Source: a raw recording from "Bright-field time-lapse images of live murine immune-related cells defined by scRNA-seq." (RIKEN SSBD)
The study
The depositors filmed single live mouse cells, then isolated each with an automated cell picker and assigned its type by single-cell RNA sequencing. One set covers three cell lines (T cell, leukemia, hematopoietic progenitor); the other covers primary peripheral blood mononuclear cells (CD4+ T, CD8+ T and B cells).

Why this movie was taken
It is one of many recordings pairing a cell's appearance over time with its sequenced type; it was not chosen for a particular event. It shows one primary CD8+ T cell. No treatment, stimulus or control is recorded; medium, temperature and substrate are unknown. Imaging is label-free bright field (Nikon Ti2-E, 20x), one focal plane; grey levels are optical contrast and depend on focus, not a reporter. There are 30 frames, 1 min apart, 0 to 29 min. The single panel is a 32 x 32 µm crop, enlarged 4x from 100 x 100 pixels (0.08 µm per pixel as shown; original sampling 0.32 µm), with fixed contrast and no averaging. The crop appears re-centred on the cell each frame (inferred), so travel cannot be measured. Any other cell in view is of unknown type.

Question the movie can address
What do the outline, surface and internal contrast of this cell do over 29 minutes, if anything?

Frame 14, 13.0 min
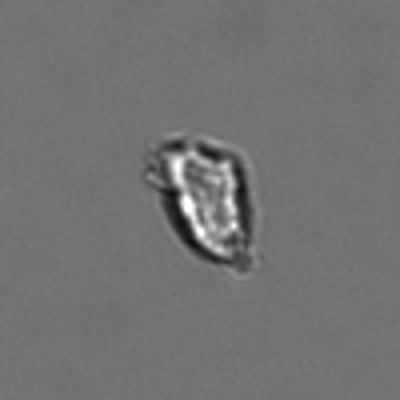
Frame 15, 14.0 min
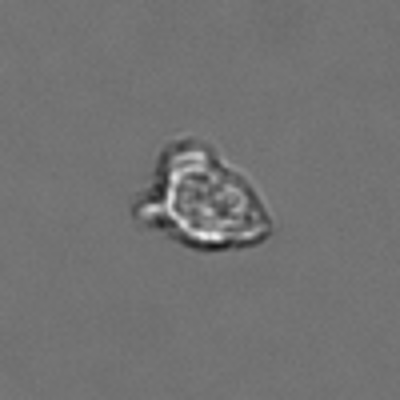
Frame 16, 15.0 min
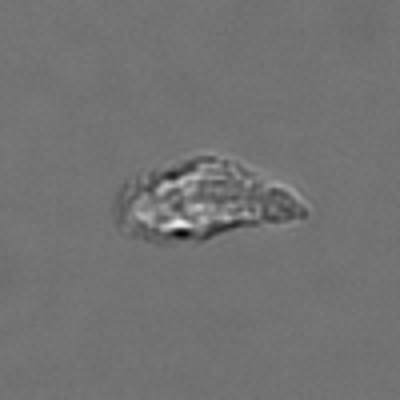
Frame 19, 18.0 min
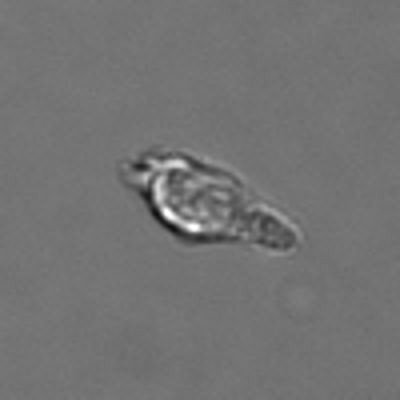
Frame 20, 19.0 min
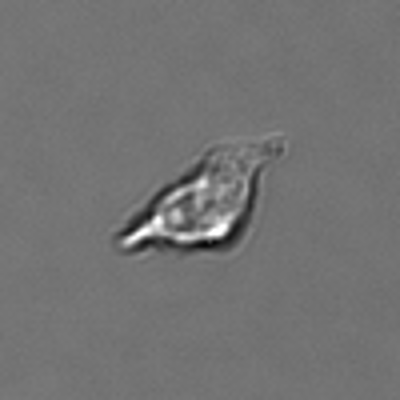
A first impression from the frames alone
The rear returns on the same side after an apparently complete rounding. At 24 min the granular rear points to the upper left. At 25 min the cell is a neckless oval with no recognisable rear, and note 17 reads the uropod as dismantled. Yet a low-contrast, finely textured peak stands on roughly the same upper side at 26 min, becomes a cap at 27, a hooked stalk at 28 and a trailing flap at 29 min. This is within a few tens of degrees of the old rear. A full polarity reset would let the rear re-form anywhere, so hidden rear memory may survive loss of shape, perhaps in the centrosome and organelles, ERM proteins or a small adhesion. The 12 min collapse gives a weaker second case, with the rear returning within about a quadrant. Two events in one cell could still be chance.

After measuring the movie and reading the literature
Blood T cell keeps its rear through rounding
In one event in one cell, a crawling mouse CD8+ T cell became nearly round for a frame and then showed what looks like its tail on roughly the same side, a shift within the range seen over two minutes without rounding, so one event gives no reason to propose a hidden memory of the rear.

The tests that could decide this claim could not be run: there is one usable event, one frame per minute, one focal plane and no rear marker.

A crawling T cell drags a narrow rear knob, the uropod, and pushes changing protrusions at the front. The first reader saw this CD8+ T cell lose its rear at 25 min and regain it on the same side, and proposed hidden memory.

The sequence is broadly there, in 1 of 1 rounding where a rear can be named. The granular end points to 120 degrees at 24 min; the cell is an oval at 25 min (aspect ratio 0.84); a peak stands near 90 degrees at 26 min, then a cap at 69, a stalk at 99 and a flap at 111. Duplicated frames and noise do not explain it. There is no averaging, but one focal plane could hide a uropod tucked under the cell, and re-centring removes travel, so which end is the rear is inferred.

Two parts fail. The oval is still elongated within 11-14 degrees of the previous axis under all four settings, although a quarter of ordinary one-minute pairs change as little. And at 12 min the rear never vanishes: a faint stalk reaches 1.77 body radii.

The rear shifts 30 degrees across the rounding. Without rounding, by hand-picked rears, the two-minute median is also 30 (11 overlapping pairs, 6-84), and 24 in plate8_91. This depends on the rule: matching the nearest later peak gives 27 across the rounding against 46.5 without, and following the longest protrusion gives 99 against 61.5. The rules disagree, so one event neither shows nor excludes extra stability. At 26 min there are three peaks, the supposed rear is the smallest, and a random old rear would fall within 30 degrees of one half the time.

No other movie repeats it (0 of 5 testable). plate3_36 enters rounding eight times, its axis changing 2 to 78 degrees, with no identifiable rear. Three movies have no clear uropod.

No source paper was found. The nearest paper, on cytotoxic T cells in collagen, says that when the uropod vanishes the rear is still recognisable by smoothness and stationarity (PMC9090490). Rear stability and directional memory are described in neutrophil-like cells (PMC8595366). What is left as new is one unlabelled example.

I favour ordinary persistence through a partial retraction (about 65%, inferred), then chance with a choice of peaks (about 22%). Hidden memory through true loss is not excluded but not supported.

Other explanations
(1) Chance, with choice of peak after the fact (about 22%). FOR: three peaks at 26 min; a random old rear would lie within 30 deg of one 51% of the time; longest peak is 99 deg from the longest at 24... at -141. AGAINST: the faint granular end stays at 69-111 deg from 27 to 29 min.
(2) True loss of the rear with hidden memory in centrosome, ERM proteins or adhesion (about 6%). FOR: directional memory is described in neutrophil-like cells; the nearest-peak rule gives a smaller shift across this rounding (27) than without (46.5). AGAINST: residual elongation at 25 min; no excess over the hand-picked baseline; one event; no label.
(3) Projection (about 7% as sole cause, possible contributor): the uropod may be tucked above or below the body at 25 min and never have gone. FOR: one focal plane; bright body with an in-focus stalk at 27 and 29 min suggests tilting. AGAINST: ordinary contrast at 25 min (SD 33). Not testable in one plane. Whole-cell rotation can likewise alter angles.

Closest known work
Nearest, PMC9090490 (passages opened): cytotoxic T cells in 3D collagen, light-sheet at 2-5 s. Same: the uropod can vanish while the rear stays identifiable by smoothness and stationarity (Fig. 1f caption); uropod retraction cycles of about 100 s in run mode; fronts tested around a relatively static uropod. Differs: 3D gel; the passages read give no rear angle across full rounding. Left as new: only one unlabelled example in a primary mouse blood CD8+ T cell.
PMC8595366 (passages opened): HL60 cells, strong rear refractory through RhoA/myosin II, some cells revert to original polarity; cites earlier directional memory partly tied to moesin (that paper not opened; search in a check did not return it). Differs: cell type, channels, imposed stimulus.
PMC2808253 (passages opened): T cell uropod stability needs microtubules; small uropod-like protrusions form and retract without them. Differs: drug-treated cell line.

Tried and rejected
Whole-outline correlation across roundings: 0.74 (4 min), -0.40 (25 min), -0.25 (27 min), no-rounding median -0.06; dominated by fronts. Body-to-outline offset at 25 min: 0.1-0.3 um, direction 4 to 88 deg by setting; unstable. Automatic rear by longest peak or tip texture: picks fronts as well. Retained axis as proof of incomplete loss: weakened, since 25% of ordinary pairs change as little. Pooled statistic over movies: not done, only 1 rear-identifiable event.

